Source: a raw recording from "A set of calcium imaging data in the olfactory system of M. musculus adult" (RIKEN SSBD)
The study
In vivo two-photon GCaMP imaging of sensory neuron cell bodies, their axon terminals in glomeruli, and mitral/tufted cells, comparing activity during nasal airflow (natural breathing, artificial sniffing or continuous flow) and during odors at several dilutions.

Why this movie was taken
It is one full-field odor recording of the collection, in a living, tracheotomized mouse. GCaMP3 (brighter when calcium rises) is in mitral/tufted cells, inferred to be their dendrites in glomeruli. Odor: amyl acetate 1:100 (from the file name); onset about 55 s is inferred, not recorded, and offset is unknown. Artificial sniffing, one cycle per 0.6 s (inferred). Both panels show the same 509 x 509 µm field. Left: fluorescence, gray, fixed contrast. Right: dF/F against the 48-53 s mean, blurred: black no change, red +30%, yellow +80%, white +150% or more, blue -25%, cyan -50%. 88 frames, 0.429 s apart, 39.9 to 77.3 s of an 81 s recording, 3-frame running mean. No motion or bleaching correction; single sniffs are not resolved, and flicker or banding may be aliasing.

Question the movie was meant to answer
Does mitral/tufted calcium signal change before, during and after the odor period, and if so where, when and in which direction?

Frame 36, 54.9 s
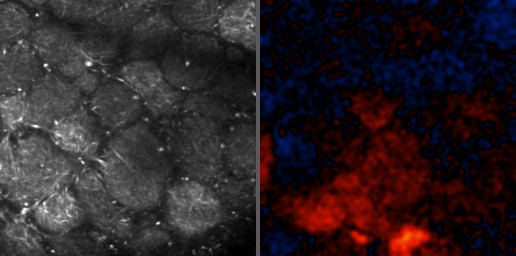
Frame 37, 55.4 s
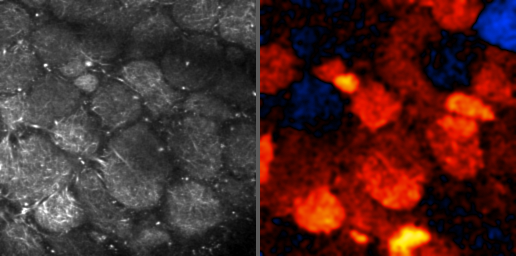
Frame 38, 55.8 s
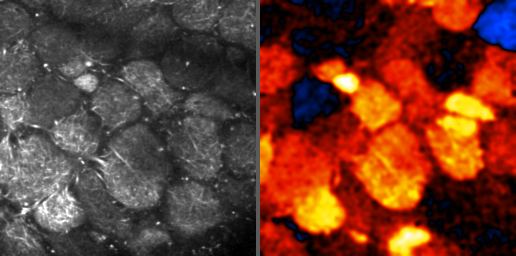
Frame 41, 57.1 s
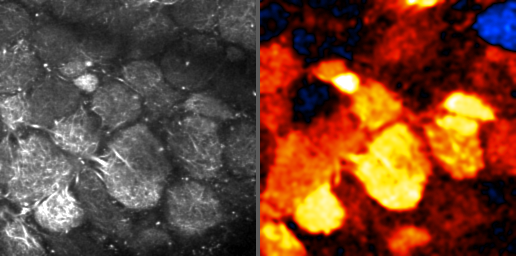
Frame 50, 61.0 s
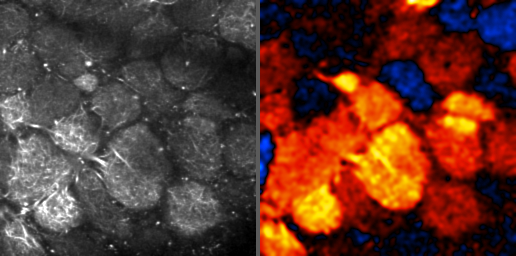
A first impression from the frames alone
First and strong responder goes silent during the odor, then fires again after offset. Seen: this tuft is the strongest responder at 54.9 s, reaches about +110% near 55.8 s, and is near baseline by 61 s. It stays quiet until the field shuts down, climbs again to about +45% near 70.4 s, and fades by about 76 s. Other glomeruli only adapt or only show an off-response; this one does both. Inference: a very sensitive receptor could drive its axons into depolarization block at 1:100, so input passes through its effective range twice, as odor rises and as it washes out. Receptor neurons can be silenced by excessive drive, so this is plausible but untested here. Delayed inhibition followed by release would look similar.

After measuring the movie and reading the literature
Sensitive glomerulus fires only as odor comes, goes
One small processing unit in the mouse's smell center responds among the first when a strong banana-like odor arrives, falls silent while the odor is on, and responds again for several seconds as it clears, in all three recordings of the same field.

The tests that would fix the mechanism (weaker odor, receptor axons, GABA block, an odor trace) cannot be run on these files. What follows separates what is seen from what is inferred.

Seen, in 3 of 3 recordings of one field: a small glomerulus at the bottom edge is flat before the odor, jumps at about 55 s, peaks near +150 to +165% at about 56 s, and is back to baseline by about 59-61 s while its neighbours stay active. It stays quiet for the rest of the odor. As the field shuts down it climbs again from about 68.7 s, to +77-82%, and fades by about 76-77 s. The trace repeats (r 0.94-0.99 with main) and the same pixels make both peaks (r 0.92-0.94).

Three claims needed narrowing. It is among the earliest responders but not proven first: bottom rows are scanned later within a frame, and after correcting for that it leads at a fixed threshold in 2 of 3 movies, by less than 0.1 s. The dip below baseline is clear in only 2 of 3. And its uniqueness is not secure: a small patch to the left does the same, while a larger glomerulus that seemed to is confounded by its surround.

Could processing have made it? The three-frame running mean and dF/F scaling broaden peaks but cannot create 8 s of silence or a second peak. Motion, duplicate frames and saturation are excluded. The excerpt ends at 77.3 s, so the last of the decay is cut.

Inferred: depolarization block, about 0.55. Conway and colleagues showed that the most sensitive glomerulus for ethyl tiglate gives steady responses to weak odor but a transient, a drop below baseline and a rebound to strong odor. The rapid fall was present in receptor axons and survived GABA-B and dopamine D2 block. A second such glomerulus responded to hexyl acetate. Against a simple match, their glomerulus lagged and had a smaller peak at strong odor, whereas this one is early and large.

Delayed inhibition, about 0.33, fits too: silence begins as other glomeruli peak and ends as they stop, one other glomerulus is suppressed in all three movies, and inhibition is a published explanation for sensitive glomeruli that weaken at high concentration.

The late response is broader and larger in area than the first, which would suit residual odor clearing through the working range, but odor was not measured.

The source paper could not be read. What remains new is one repeatable amyl acetate example, in one field, of a response shape already described.

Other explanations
1) Delayed intra- or interglomerular inhibition, then release, about 0.33. FOR: silence begins as other glomeruli peak and ends as the field shuts down; suppression during the odor in the (148,83) glomerulus, 3 of 3; off-responses along the top of the field; Subramanian et al. explain high-affinity, rise-then-fall glomeruli by inhibition. AGAINST: they say those falls are not rapid adaptation; Conway found the transient in receptor axons. A mixture with block is possible.
2) Ordinary receptor adaptation or transmitter depression, about 0.08. FOR: explains the decay. AGAINST: does not itself give a second, longer response.
3) Mechanical, valve or airflow response at both switches, about 0.03. AGAINST: the second response lasts about 6 s and is localized. Airflow was not recorded.
4) Artefact, about 0.01. Motion, duplicate frames and saturation are excluded, and adjacent tissue at the bottom right stays near +10% during the odor. Scan order can create part of the early lead, not the silence or second peak.

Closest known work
NEAREST: PMC11633753 (Conway 2024, Sci Adv; passages opened). SAME: most sensitive glomerulus, mitral/tufted GCaMP, transient then below baseline then rebound at strong odor; a second such glomerulus for hexyl acetate, a related ester; attributed to spike failure in receptor neurons. DIFFERENT: ethyl tiglate and hexyl acetate, GCaMP6f, dose series and axon imaging; its primary glomerulus lagged and had a smaller peak at strong odor. LEFT AS NEW: one amyl acetate example, mechanism untested.
PMC11908152 (Subramanian 2025 preprint; passages opened). SAME: sensitive mitral/tufted glomeruli respond less at high concentration; isoamyl acetate among the odors. DIFFERENT: explained by inhibition; not rapid adaptation.
PMC3578271 (passages opened). Separate ON and OFF juxtaglomerular neurons, isoamyl acetate; no dual tuft in the passages read.
PMC8059884 (passages opened). Biphasic glutamate signal in 3.5% of glomerulus-odor pairs; suppression mostly presynaptic.
PMC6397952 (passages opened). ON/OFF-like mitral/tufted responses to concentration steps.
PMC3610170 (passages opened). Awake offset responses may come from sniff bursts; less likely under artificial sniffing.
PMC5719977 and PMC5517565: passages opened, no such case found.
Tadres 2022 (PMC9757753), depolarization block in fly larvae: seen only as a citation, not opened.

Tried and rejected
That it is clearly the first responder: narrowed after correcting for scan row and using fixed thresholds. That the (148,83) glomerulus is a second full case: withdrawn, its on-peak equals its surround. Scattered hits: the pixel search on pre-odor windows gives 38, 36 and 2 px, largest cluster 16, 24 and 1 px, none in all three movies. Motion, duplicate frames, saturation: rejected. Trial-to-trial timing to separate block from inhibition: uninformative, since onset jitter of about 0.35 s shifts the whole field.

